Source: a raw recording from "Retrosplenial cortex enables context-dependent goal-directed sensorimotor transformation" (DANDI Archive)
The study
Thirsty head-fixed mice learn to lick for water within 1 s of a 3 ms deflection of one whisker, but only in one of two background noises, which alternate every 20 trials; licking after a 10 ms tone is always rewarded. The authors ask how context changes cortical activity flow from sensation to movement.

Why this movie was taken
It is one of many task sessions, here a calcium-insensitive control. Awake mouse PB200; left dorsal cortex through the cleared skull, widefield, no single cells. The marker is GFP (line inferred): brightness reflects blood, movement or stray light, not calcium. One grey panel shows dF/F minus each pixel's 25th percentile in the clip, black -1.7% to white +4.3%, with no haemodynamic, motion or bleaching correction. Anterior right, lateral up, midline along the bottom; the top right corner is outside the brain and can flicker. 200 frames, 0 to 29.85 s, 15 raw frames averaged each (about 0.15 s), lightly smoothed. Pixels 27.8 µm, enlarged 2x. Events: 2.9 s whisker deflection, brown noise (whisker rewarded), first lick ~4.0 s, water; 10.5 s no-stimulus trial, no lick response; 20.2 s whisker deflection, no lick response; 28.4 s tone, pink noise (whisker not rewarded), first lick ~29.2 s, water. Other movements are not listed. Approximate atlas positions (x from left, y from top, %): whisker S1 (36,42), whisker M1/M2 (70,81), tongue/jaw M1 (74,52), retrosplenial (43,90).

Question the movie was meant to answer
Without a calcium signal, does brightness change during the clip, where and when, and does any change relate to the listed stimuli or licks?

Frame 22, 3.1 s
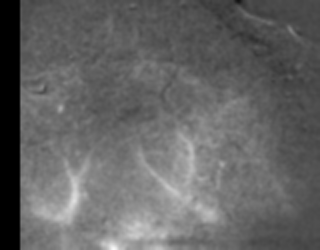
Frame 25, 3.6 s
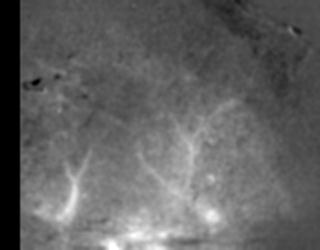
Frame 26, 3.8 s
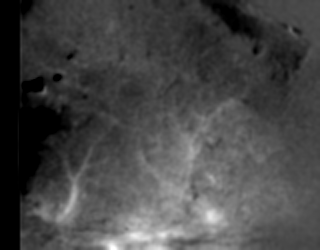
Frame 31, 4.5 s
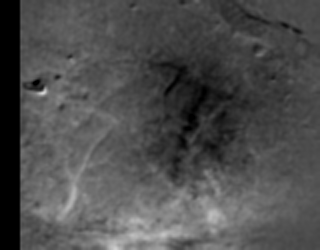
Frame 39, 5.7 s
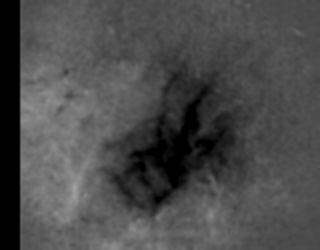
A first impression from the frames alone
Venous brightening appears to recruit tributaries upstream, away from the midline sinus. Seen: the midline, forked trunk and near-midline parietal branches are bright at 3.1 s. The anterolateral tributary joins by 3.6 s, and the lateral limb of the fork can be traced toward whisker S1 by 3.8-4.2 s. After the tone the trunks are bright at 28.7-28.9 s, and a transverse vein near whisker S1 joins by 29.9 s. Known: pial venous blood in this region drains toward the sagittal sinus, so a wash-out of fresh or oxygenated blood should travel downstream. Inference: an order from sinus to tributary fits a venous pressure or collapse front, or tension pulling the brain, better than wash-out. It would be a mechanical signature separable from neurovascular coupling. Weak point: the lateral limb shortens briefly at 3.6 s and is already fairly long at 20.4 s, and thin vessels may simply cross the visibility threshold later.

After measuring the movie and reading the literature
Brightening brain veins show no consistent outward spread
Veins on top of a moving mouse's brain suddenly look brighter, and although one branch often stands out later than the rest, timing along the veins does not show a consistent wave running outwards from the midline.

First, what could not be tested. Without raw frames I could not correct motion, resolve less than 0.15 s or measure vein diameter. My own explanation for the late branch, darkening of neighbouring tissue, failed its direct test.

The brightening itself is real. The midline and main draining veins become bright lines in all three episodes of this calcium-insensitive movie, and similar lines appear in all three other movies opened. The first reader saw the lines grow outwards and inferred a pressure or collapse front running against blood flow.

The posterior fork does not support that. Scaled to its own peak, no fork limb segment was reliably later than the trunk in 18 measurements, three segments over six events in two sessions of one mouse. In one event the outer limb led by about 1.7 frames. A simulated simultaneous onset reproduces the weak limb's late or missing visibility.

The anterolateral tributary speaks against simple synchrony. Its near part was reliably late in four of six events and its far part in three of six, including all three here. The transverse line was late in three of three here and none of three in the other session. A visibility threshold does not explain these delays. Yet the order within the tributary is wrong for an upstream front: the far part came first in four of six events.

I had argued that this tributary brightens with the trunk and only looks late because tissue darkens. Its raw brightness does rise with the trunk, but mostly together with its flanks, so that is weak evidence. Adding flank brightness to a model improved the fit in three of four events but predicted onset far too early (frame 21.6, observed 24.4). The delay therefore stays unexplained. It is sensitive to a shift of one or two pixels, and movement is plainly present: features outside cortex change in the same frame and predict trunk contrast with R2 0.81 and 0.88.

What causes the step is inferred. Early blood loss from large draining veins at movement onset is published (PMC11931294), and GFP brightening through blood occlusion is known (PMC12119086). Symmetric profiles argue against lateral shift, not against defocus. The source paper shows GFP controls as averages; I found no discussion of veins.

What remains is a largely known venous or movement signal, no consistent outward front at this resolution, and one tributary in one mouse whose frequent lateness needs registered 100 Hz data.

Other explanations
1. Motion or axial defocus makes the step. For: edge features outside cortex change in the same frame (rms 3.6, 7.0, 10.3 at frames 21-23); patterns from those regions predict trunk contrast (cross-validated R2 0.81 here, 0.88 in rec_16214411) and AL1 (0.60, 0.40). Against: symmetric vein profiles, not doublets, which does not exclude defocus. About 40% as main cause of the step.

2. Retrograde venous pressure or collapse front. For: AL1 late in 4 of 6, AL2 in 3 of 6, transverse line in 3 of 6. Against: fork late in 0 of 18; fork limb leads in one event; distal AL precedes proximal AL in 4 of 6. A front crossing the field within one 150 ms frame is untested. About 8% for the visible order.

3. Downstream wash-out. For: fork limb leads at 13.3 s; AL2 before AL1 in 4 of 6; outer limbs visible before the midline in frames 136-139 of rec_16214411. Against: AL later than trunk, and most fork onsets synchronous. About 5%.

4. Visibility threshold alone: explains the fork, not AL or transverse line.

5. Calcium: excluded if the inferred GFP label is right.

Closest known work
Nearest: PMC11931294 (Eyre et al. 2025, opened, passages and discussion). Same: in awake head-fixed mice, large veins draining to the sagittal sinus lose haemoglobin early at movement onset, before cortical influx; compression by intracranial pressure and startle artefact are discussed. Differs: intrinsic imaging, locomotion, no timing along a vein in the passages read. Left as new: only the unexplained, inconsistent lateness of one tributary.

PMC12119086 (opened, passages): GFP rises about 1% at locomotion onset, attributed to haemodynamic occlusion, sometimes vessel-shaped. Differs: mainly two-photon, locomotion and visual tasks.

PMC4181491 (abstract opened): dural vessels mostly constrict, pial veins dilate slowly, during locomotion.

PMC9191662 (opened, passages): fast two-photon flow; no upstream front in passages read.

PMC7481125 (listing only): retrograde dilation in pial arteries, not veins.

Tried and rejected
Missing tests: motion registration, millisecond kymographs from unaveraged 100 Hz frames, vein diameter, flow direction, EMG and video; none possible with these files.

Could processing produce it? Averaging 15 frames hides propagation under 0.15 s; percentile subtraction and fixed grey limits affect when weak limbs become visible; the clip ends during the tone response, so peaks there are cut short. Flank subtraction can shift onset.

Flank-darkening model: failed to predict AL lateness. Shared-scale kymographs saturate and suggest a false front. Lateral path offset changes AL1's early/late ratio from 0.09 to 1.25 over +/-3 px, and trunk's from 0.62 to 1.71, so timing is position-sensitive. Intervals cover frame noise only, not path error. Events at frames 106 and 139 of rec_16214411 have unsteady baselines. Transverse path wanders beyond x=115 in that movie.

